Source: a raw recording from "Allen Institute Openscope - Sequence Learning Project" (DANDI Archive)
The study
Head-fixed mice on a running wheel passively watch three 2 s natural movie clips (A, B, C) while two-photon microscopy images visual cortical areas before, during and after training on the fixed order A-B-C. It asks whether neurons come to predict a learned sequence, and whether this is common to several areas.

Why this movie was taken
One of many recordings, not chosen for what it shows; random-order session, no earlier training on record. Awake female mouse 688425, 142 days old, Cux2-CreERT2;Camk2a-tTA;Ai93: GCaMP6f in upper-layer excitatory neurons brightens when a cell fires. Anteromedial visual cortex (AM), 175 µm deep. Left: fluorescence. Right: same field as dF/F against each pixel's clip median, 0% black to +158% white; flickering speckle is noise. 1.21 µm per pixel; 142 frames, about 0.42 s apart, each averaging 4 raw frames, so brief events are blurred. Motion-corrected, smoothed; orientation uncertain. Onsets (s): B 0.8, A 2.8, B 4.8, C 6.8, grey 8.8, B 10.8, C 12.8, 14.8, B 16.8, A 18.8, 20.8, B 22.8, A 24.8, 26.8, grey 28.8, 30.8, A 32.9, 34.9, grey 36.9, C 38.9, 40.9, B 42.9, 44.9, grey 46.9, C 48.9, A 50.9, C 52.9, 54.9, grey 56.9, B 58.9. Running averages 0-19 cm/s, lowest at 24-27 s.

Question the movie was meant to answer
Which cells change brightness, when, and does this relate to the clips, grey screen or running?

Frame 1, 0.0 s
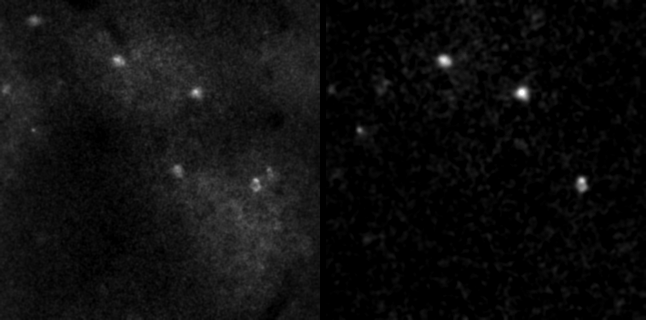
This is layer 2/3 of area AM, a higher visual area, in an awake mouse. Excitatory neurons here combine visual input from other cortical areas and thalamus with local recurrent signals and signals linked to running and arousal. When a neuron fires, calcium enters through voltage-gated channels and GCaMP6f brightens. The signal then decays over several hundred milliseconds as calcium is cleared, so each frame reports recent spiking, with single spikes largely lost. In other recordings, upper-layer neurons fire sparsely, each favouring particular features or moments of a clip. The random clip order tests responses before any sequence has been learned.

About 1.2 s into a clip C that began before the recording, most of the population is quiet, but three somata are well above their own clip medians, with a fainter small source and two weaker ones apart from them. A moment in C could have driven them; running or spontaneous activity could too. Clip B has not begun, so it cannot be the cause. One active cell looks like a ring with a dimmer centre, as expected when GCaMP is kept out of the nucleus. Several other somata are visible in fluorescence but near their medians, so their brightness probably reflects resting calcium or indicator level. The diffuse glow is mostly neuropil, dimmer in places, perhaps beneath surface vessels.

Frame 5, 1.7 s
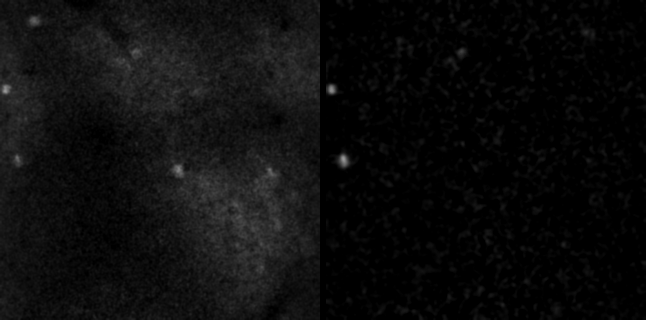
The active set of neurons turns over between late C and the onset of clip B. The three bright somata and the small source fall almost to baseline within one frame, while C is still playing, so their firing had stopped or dropped sharply partway through the clip. GCaMP6f can lose a brief transient about this fast. A focus shift is less likely, since neighbouring resting somata keep their brightness.

Different cells then take over. A neuron at the edge of the field brightens from about B's onset and is clearly elevated by 1.3 to 1.7 s. A second soma near it is faint at 1.3 s and much brighter at 1.7 s, about 0.9 s into the clip. A weaker source in the neuropil-rich region rises near onset and is gone by 1.7 s, while a faint one near a previously active cell persists.

These staggered rises could reflect tuning to different moments of B, and a single pass cannot exclude spontaneous firing. For the second soma, tuning is the better reading: in a recording of the same field four days later it brightens at this phase in all six B clips. Most neurons remain near their medians.

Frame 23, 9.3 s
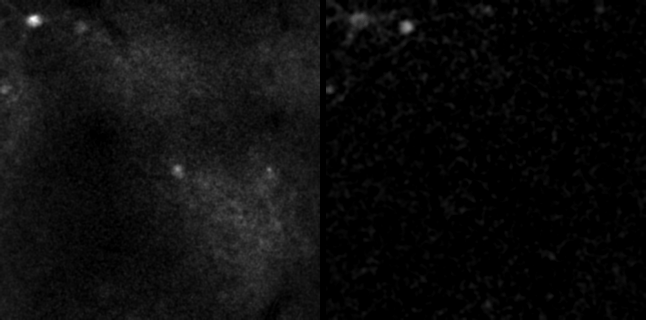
Activity keeps passing between small sets of neurons, some of them tied to moments of the clips. The soma that fired 0.9 s into the first B is quiet in A and returns only at noise level about 0.7 s into the second B. The edge neuron peaks at 7.6 s, 0.8 s into C, and decays into grey, which argues against a response exclusive to B. At 8.0 s, 1.2 s into C, the ring-like soma, one other soma and the small source active at 0.0 s brighten again, more weakly and at the same phase of C. Two further somata rise at 2.5 s, in late B, before A begins; one returns faintly at the end of the second B. During A, at 4.2 s, the faint source that had persisted in B is strongly active.

The strongest event is in a previously resting corner soma, whose branching processes also brighten. It begins at 4.6 s, around the end of A, and peaks at 5.0-5.5 s, so B is not clearly its cause. A burst with action potentials backpropagating into its dendrites would probably do this. Its calcium falls through 8.8 s, then rises again by 9.3 s in early grey, alongside a new neighbour.

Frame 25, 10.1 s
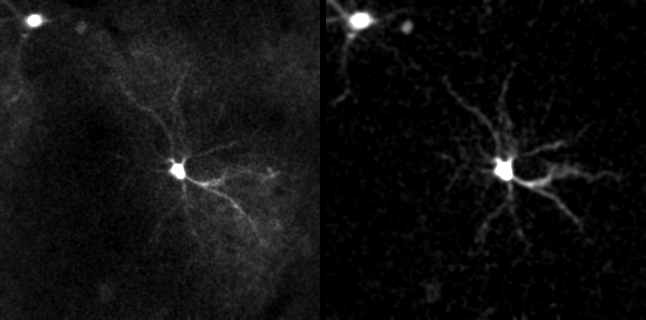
Two neurons fire strongly during the grey screen while nearly all others stay near baseline. A central neuron, at its median at 9.3 s, brightens along with its dendrites by 9.7 s, about 0.9 s into grey, and is far brighter by 10.1 s. Since GCaMP6f rises within roughly 100 ms of a spike, this continued climb suggests sustained firing or repeated bursts. Calcium rises in dendrites on all sides, favouring a whole-cell event, probably backpropagating action potentials opening dendritic calcium channels, over a spike confined to one branch. Soma and dendrites brighten too close together to show which led.

The corner neuron's second rise proves to be another large event, again reaching its dendrites. It began in grey at 9.3 s, whereas the first began as A gave way to B, so no single stimulus accounts for both. Its neighbour stays moderately active, while the edge neuron fades. A delayed grey response, shared input or coincidence could explain the overlap; the lack of a broad neuropil rise argues against population-wide activation. Later grey periods can test this.

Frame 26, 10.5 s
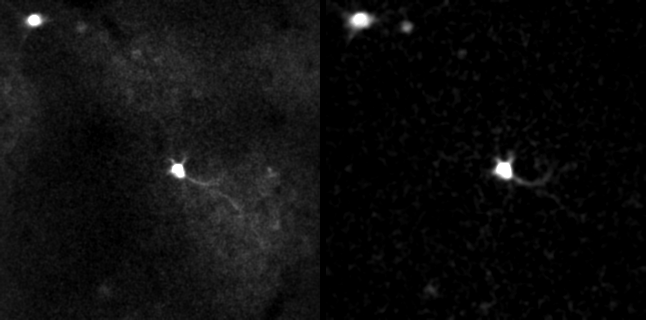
Both strongly active neurons have probably slowed or stopped firing, and calcium is clearing from their dendrites first. In the central neuron, thin branches that were bright on all sides at 10.1 s are nearly back to baseline by 10.5 s, while the soma, the stubs of its dendrites and, more weakly, one thicker branch stay elevated. The corner neuron shows the same pattern, its soma bright but its processes almost gone. Thin dendrites have more membrane per volume, so pumps and exchangers usually clear their calcium faster than the soma's. The somata are at the display's ceiling, however, so they may have fallen too, and weaker dendritic signals sink into noise sooner. A focus shift is less likely, since the neuropil looks unchanged.

The dendritic decline begins during grey, before clip B at 10.8 s, so B cannot have ended this activity. Its near-simultaneous onset in both cells could reflect a shared loss of drive or coincidence. The corner cell's neighbour remains moderately active.

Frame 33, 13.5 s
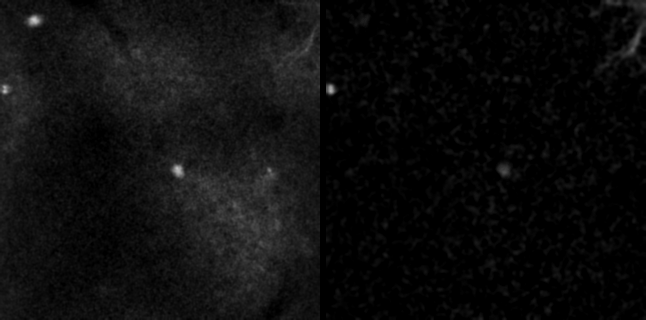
Calcium is draining from the two neurons that burst during grey, and the third B does not restart them. Their dendrites are at baseline by 10.9 s, but the somata decline steadily over about 3 s: the corner cell almost reaches its median, while the central one stays elevated. That supports faster dendritic clearance. The somatic tail outlasts typical GCaMP6f decay, so a heavy calcium load or sparse residual firing probably prolongs it.

Clip-timed activity returns elsewhere. The soma that fired 0.9 s into the first B brightens again at 11.8 s, 1.0 s into this one, which makes it a good B candidate. The two somata that rose at the end of the first B also rise together again at 12.6 s, 1.8 s into this B, and stay bright across C's onset, so late B rather than C probably drives them. Another soma is active from about B's onset and quiet by 11.8 s.

At 13.5 s, 0.7 s into C, the edge neuron is bright, as it was 0.8 s into the previous C. Branching dendrites at the opposite border fill too. They probably belong to a neuron outside the imaged area or plane; backpropagating spikes or a local dendritic spike could explain them.

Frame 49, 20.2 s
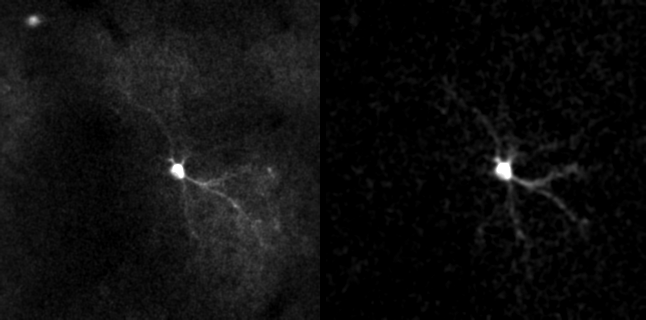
The central neuron, which burst during grey, fires strongly again during A, so its activity is not exclusive to grey. It was at its median at A's onset, rises by 19.8 s, and by 20.2 s its soma and dendrites on all sides are bright. This again suggests a burst with backpropagating spikes. The corner neuron is not silent: its soma nearly doubles in brightness at 18.9 s and stays there, though the rise hardly exceeds its raised clip median. It again precedes the central cell, so shared input remains possible. A response to a moment in A is also possible.

Clip C produces the clearest group event. At 13.9 s, 1.1 s into C, the three somata and small source seen at 0.0 s brighten together with two other faint sources; in the next C only the ring-like soma returns clearly, and weakly. The edge neuron is bright 0.7-0.8 s into each of the last three C clips. Several repeats make chance a poor explanation, although the strength varies greatly.

An upper soma fires strongly 0.8 s into the second C and again, less strongly, about 0.9 s into B. The soma that prefers B also recurs at 17.7 s. The border dendrites do not return.

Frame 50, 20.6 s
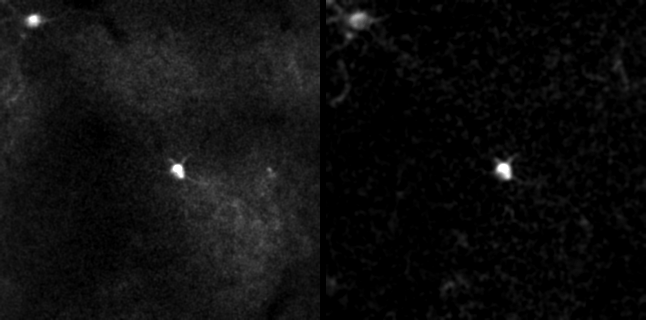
The central neuron's burst has probably ended: calcium has left most of its dendrites within one frame, while the soma and short dendritic stubs remain bright. This repeats the grey-screen event and strengthens the case for faster clearance in thin processes. The soma is still at the display's ceiling, so some decline or residual firing there could be hidden. Because the dendrites dim about 0.2 s before the next A, that clip's onset is unlikely to have stopped the burst.

The corner neuron, moderately bright since A's onset, now fires hard enough to fill its nearby processes with calcium, as it did at the end of the first A at 4.6 s. Its smaller rise at 18.9 s came before the central neuron's burst, and this larger one comes after. The two cells therefore overlap without a fixed delay between their main events. Loosely shared input, drive from late A, running-linked drive or coincidence all remain possible.

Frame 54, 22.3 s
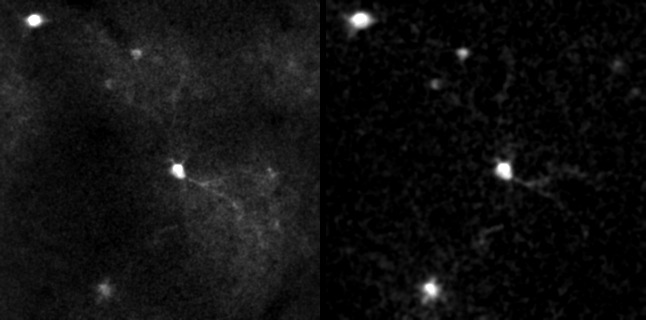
A small group of neurons becomes active about 1.1 to 1.5 s into the repeated A, and the central neuron fires again within A. Its somatic calcium drains through 21.9 s, then rises sharply by 22.3 s, 1.5 s into the clip, about half a second later than its first rise in the previous A. This new rise means renewed firing, since clearance alone cannot reverse the decay. The loose timing and its grey burst make an A response weak, and a roughly 2 s intrinsic or running-linked rhythm could mimic the match. Dendritic calcium is now clearest in one forked branch, perhaps because this event is weaker or caught at a different phase.

The corner neuron leads here: it holds steady through 21.5 s, bursts with its dendrites at 21.9 s, then loses dendritic calcium while its soma stays bright, again supporting faster dendritic clearance. A lower soma and a weaker upper one strengthen over the last two frames; the upper one also fired late in the first A. Shared clip or state-linked drive, or coincidence, could explain the group.

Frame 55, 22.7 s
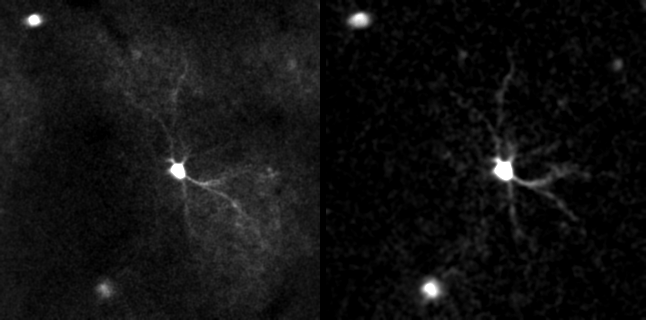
The central neuron's burst intensifies late in the repeated A, with calcium now filling its whole visible dendritic tree. At 22.3 s only the forked branch stood out; by 22.7 s that branch is brighter, others on all sides have appeared, and the soma is brighter still. The earlier frame therefore probably caught the event building up, rather than a weaker one. Further spikes backpropagating into the dendrites would explain this, with the forked branch perhaps showing first because it is thicker or better in focus.

The match to A loosens: its dendrites were already dimming 1.8 s into the previous A, but are strongly filled 1.9 s into this one. B cannot have started the event, which was under way by 22.3 s.

The group does not stay together. The corner soma declines, as expected during clearance, and two upper somata fall nearly to baseline, while the lower one stays active. Brief overlap therefore explains these cells better than sustained common drive.

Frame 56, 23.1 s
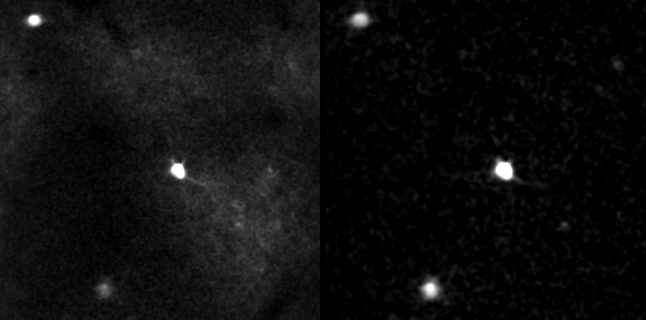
The central neuron has probably stopped firing or slowed sharply, because calcium leaves nearly its whole visible dendritic tree within one frame. At 23.1 s only short stubs and a faint length of the thicker forked branch remain, while the soma stays at the display's ceiling, hiding any decline there. This is the third burst to end this way, after the grey and first A events. It fits fast clearance from thin processes and slower clearance from the soma and thicker branch.

Clip B began about 0.3 s earlier, so a B-related loss of drive or added inhibition is possible. However, the previous two bursts faded before a clip change, so B is not needed to explain this one.

The corner soma keeps declining, and the lower soma dims only slightly, consistent with clearance or weak continued firing. No other soma clearly switches on in B's first moments.

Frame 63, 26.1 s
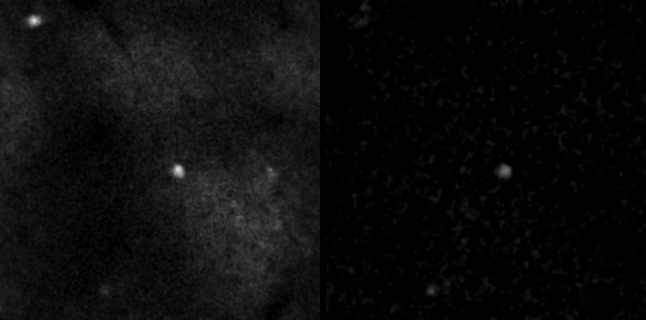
The upper-layer population falls almost silent as calcium drains from the three recently active somata and little new firing replaces it. The central, corner and lower somata all dim progressively, and only the central one remains clearly elevated at 26.1 s. Calcium clearance, perhaps slowed by heavy loads or sparse residual spikes, would explain these long tails.

One exception is a brief event about 0.8 s into B. An upper soma brightens sharply at 23.6 s, and the edge-side soma that had fired at this phase of earlier B clips is clearly active again, with a weaker source at the opposite edge. All fade within about a second, suggesting short bursts or a few spikes with light calcium loads. For the edge-side soma, this repeat favours drive from one moment in B.

The quiet overlaps the slowest running, but in AM running correlates on average with lower, not higher, activity during stimuli (PMC8967903), so the stop is not an obvious cause. The central neuron's dendrites had emptied by 23.1 s, so the 24-27 s slowdown cannot have ended its burst. It has not fired again 1.3 s into A, already later than its first rise in the A at 18.8 s.

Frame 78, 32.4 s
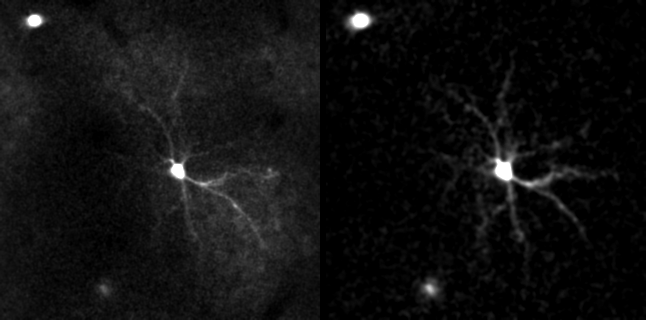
The corner, lower and central neurons become active again during unbroken grey, so no change of picture set this off. The corner soma brightens slightly from about 27.8 s in late A, climbs faster from 29.9 s and bursts at 30.7-31.1 s, filling its dendrites. By 32.4 s those have emptied while its soma stays bright, and the central neuron has fired strongly enough to fill its whole dendritic tree. The lower soma is elevated too.

The central neuron now looks like a weak A candidate: its calcium simply drains through both later A clips, coming close to its median by 29.4 s, with no new burst in either. Slow running overlaps the first of these clips but not the second. Grey onset at 28.8 s also fails to trigger it promptly.

These three cells were also active together around 22.3 s, and a corner rise has preceded each of the four central bursts so far, by about 0.4 to 1.3 s. Loosely shared internal or state-linked drive is therefore plausible. The corner neuron also bursts without the central one, as at 4.6 s, so there is no fixed relay.

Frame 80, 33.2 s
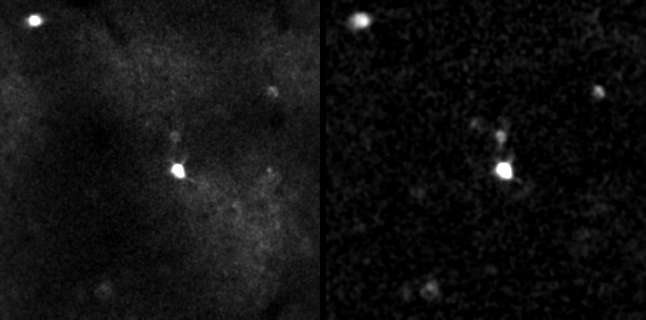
The central neuron's burst winds down while a few other cells become active just after the grey screen gives way to clip A. Its outer dendrites have lost most of their calcium by 32.8 s, leaving the thicker forked branch and short proximal stretches, and only a short stub remains by 33.2 s. This fourth decay again favours faster clearance in thin processes. It was under way by about A's onset, so A probably did not end the burst. The corner and lower somata dim too, consistent with clearance.

At 33.2 s, about 0.3 s into A, a soma beside the central neuron and another near the upper side edge rise from baseline, with a weaker source nearby. The side-edge soma is the one that was active at 10.9-11.4 s, just after the first grey gave way to B. It has now fired at two changes from grey to different clips, so a response to the picture's return is a better guess than tuning to A. Neuropil is also about 9% above its median, which suggests broad synaptic drive at this change. Spontaneous or running-linked firing remains possible.

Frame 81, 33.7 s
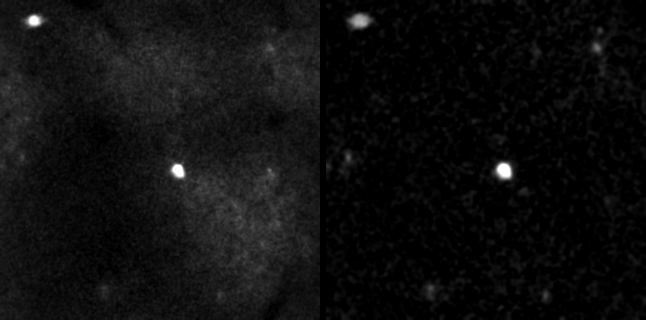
The cells that joined just after clip A began fired only briefly, and a different, weaker set replaces them. The soma beside the central neuron and the one near the upper side edge are back near baseline by 33.7 s, as is the weak source nearby. Such a fast return suggests one or a few spikes with little calcium to clear. If the change from grey to A drove them, the response was transient.

About 0.8 s into A, another small soma rises farther up the same side, perhaps with a faint process. It also fired 1.0 s into the first A, at 3.8 s, though not in the four A clips between. A moment in A therefore probably drives it unreliably: in a recording of the same field four days later, it fires at about this phase in all five complete A clips. Weaker sources appear near the opposite edge and in the lower field, close to noise. This handover is what tuning to successive moments of A would produce.

The central neuron's last dendritic stubs empty while its soma stays at the display's ceiling, and the corner soma dims further, both consistent with continued clearance.

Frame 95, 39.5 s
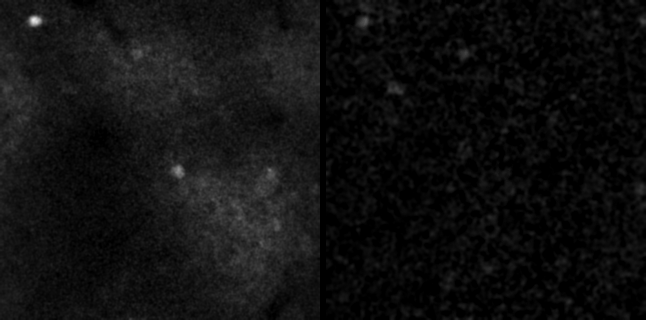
Calcium drains from the central neuron for about 6 s with no new large burst, returning its soma to its median by 39.5 s. Clearance, perhaps slowed by a heavy load or occasional spikes, would explain this long tail. At 36.6 s, 1.7 s into the second A, its dendrites are empty and its soma has not risen, which weakens it further as an A candidate.

The corner neuron, by contrast, bursts again at 34.9-35.3 s, as one A gives way to the next: its soma returns to the display's ceiling and its processes refill, then empty by about 35.3 s. It also fired as A ended at 4.6 and 20.6 s, so late A may help drive it, although several A clips pass without a burst. The lower soma rises faintly with it.

Dendrites at the upper side border fill by 36.6 s and empty by 37.4 s, along the branch that filled at 13.5 s. A neighbour of the corner cell is weakly active early in grey, as in the first grey. At 39.5 s, 0.6 s into C, two upper somata rise weakly while fluorescence across the field is about 10% above its median. The tissue does not shift, so this is probably neuropil activity as C replaces grey, as at 33.2 s.

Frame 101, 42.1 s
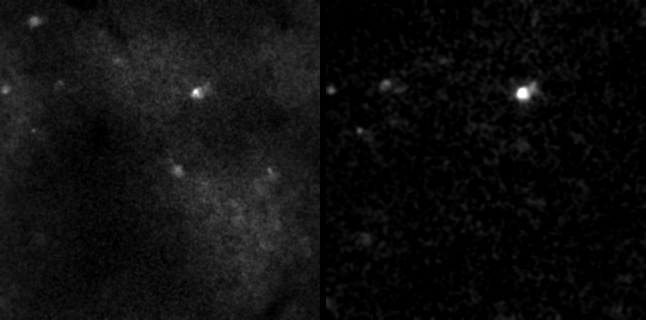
The C-linked group fires in both of two successive C clips. One of the three somata active 1.2 s into C at 0.0 s fires strongly by 40.0 s, 1.1 s into this C, and is almost at baseline by 40.8 s. When C repeats at 40.9 s, it stirs weakly at 41.7 s and is strongly active again by 42.1 s, 1.2 s into the clip, with a small adjoining body or process also bright. Its fast fall suggests a brief burst with a modest calcium load.

The small source near one edge, another in the lower field and a third in the upper field recur at both moments, as they had at 0.0 and 13.9 s. The group has now appeared in several C clips in very different surroundings, so one moment in C probably drives it. A 2 s rhythm would not pick out C. Each member's strength varies: two somata that led at 13.9 s are weak here.

Other cells differ in timing. Two somata near the central neuron flash at 40.8 s, 1.9 s into the first C. The edge neuron, bright 0.7-0.8 s into earlier C clips, is silent in the first of these and active by 41.2 s in the second.

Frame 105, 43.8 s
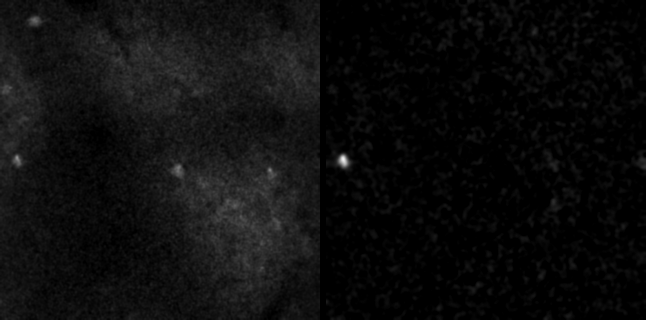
The C-linked activity ends before the clip does, and a different neuron takes over in B. The upper soma loses most of its calcium by 42.5 s, and the faint edge and lower-field sources fade with it, suggesting a brief burst. Its neighbour brightens slightly as it falls, and by 42.9 s remains as a rounded, weakly active body. It is therefore probably a second soma rather than a process, firing slightly later or clearing calcium more slowly.

A ring-like soma in the neuropil-rich region is active only at 42.5 s, 1.6 s into C, consistent with a few spikes.

B opens with little activity. Then a soma near one edge rises from baseline to strongly active within one frame, by 43.8 s, 0.9 s into the clip. It is the soma that fired 0.9 s into the first B, and it has brightened 0.7-1.0 s into every B since, though only at noise level in the second, and not clearly in A, C or grey. This is good evidence for drive by one moment in B with variable strength. The neuropil stays steady, arguing against population-wide arousal.

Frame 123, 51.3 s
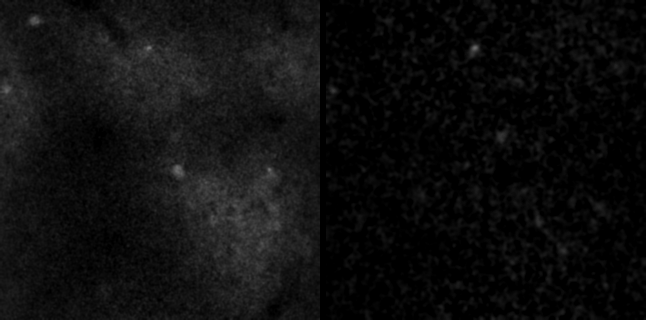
Clip-timed firing continues. The B-preferring soma, cleared by 45.0 s, rises only faintly at 45.4-45.9 s, 0.5-1.0 s into the repeated B: the right time, but close to noise. Another soma fires 1.3 s into the first of these B clips, as it had in two earlier ones. The two somata that rose at the end of earlier B clips bracket the second B: one is bright from 45.0 to 45.4 s, just after the first B ends, and both at 46.7-47.1 s, as the second ends.

The C-linked upper soma returns at 50.1 s, 1.2 s into C, with weak partners near the edge and in the lower field, and is at baseline by 51.3 s. A neuropil-region soma joins it. Two others repeat their late-C timing: one fires 1.6 s in, as at 42.5 s, and one about 2 s in, as at 40.8 s.

The side-edge soma that fired just after two earlier grey periods is bright again at 49.2 s, 0.3 s after grey gives way to C.

Grey brings near silence at 47.5 s, but the lower soma is strongly active by 48.8 s, just before C, so C cannot have driven it. Early in A, another upper soma fires moderately.

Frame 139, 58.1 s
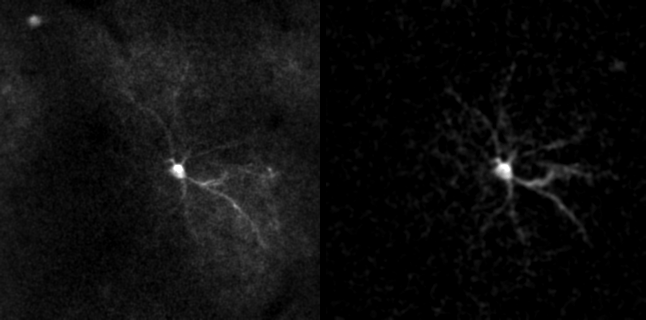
The C-linked group responds again, with a different balance. At 53.8 s and 56.0 s, about 1 s into each C, the ring-like soma leads while the small edge, upper and lower-field sources and the other two somata of the group are weak. The brightest cells at 55.5 s are others: the edge neuron, 0.6 s into C as in most C clips, and an upper soma that also fires in A and B. Two further somata are faint late in the previous C and stronger late in this one, both 1.8-1.9 s in.

At 51.7 s, 0.8 s into A, the soma that fired 0.8-1.0 s into two earlier A clips is active again. The corner neuron bursts late in A, filling its dendrites by 52.6 s, as near the end of three earlier A clips. They empty by 53.4 s while its soma stays bright, and the border branch fills once more.

The central neuron, at its median at 57.6 s, then bursts through its whole dendritic tree by 58.1 s, 1.2 s into grey. B has not begun, so it cannot be the cause. The greys at 36.9 and 46.9 s brought no burst, so grey is not a reliable trigger. The corner soma rises modestly at 57.2-57.6 s without bursting, again before the central cell.

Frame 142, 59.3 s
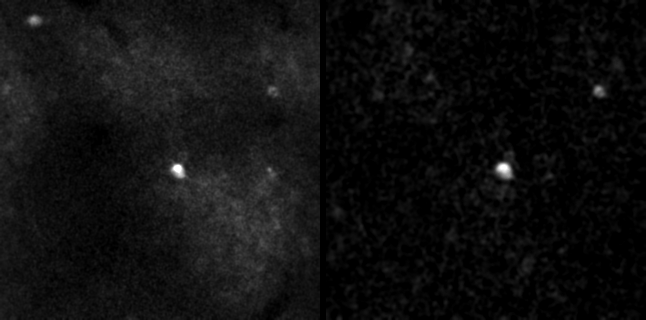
The central neuron's grey-screen burst peaks and ends, and its calcium clears from the outside in. At 58.5 s its soma and proximal dendrites are brighter than at 58.1 s while several outer branches dim, suggesting that late spikes still load the cell body as thin dendrites clear. By 58.9 s only stubs and a faint length of the thicker forked branch remain. By 59.3 s these are almost gone and the soma has visibly dimmed, though it is still strongly elevated. This is the fifth burst to favour faster clearance from thin processes. Outer dendrites fade before B's onset, so B did not start the decline.

A soma near the upper side edge, barely visible around B's onset, is clearly active 0.4 s into the clip. It is the same soma that fired just after grey gave way to B at 10.8 s, to A at 32.9 s and to C at 48.9 s; it was only faint after the grey at 36.9 s. That pattern suggests a response to the picture's return rather than to one clip. It may depend on state, since in a recording of the same field four days later it does not follow most grey periods. Most other neurons stay near their medians, so B's opening does not recruit the population broadly.

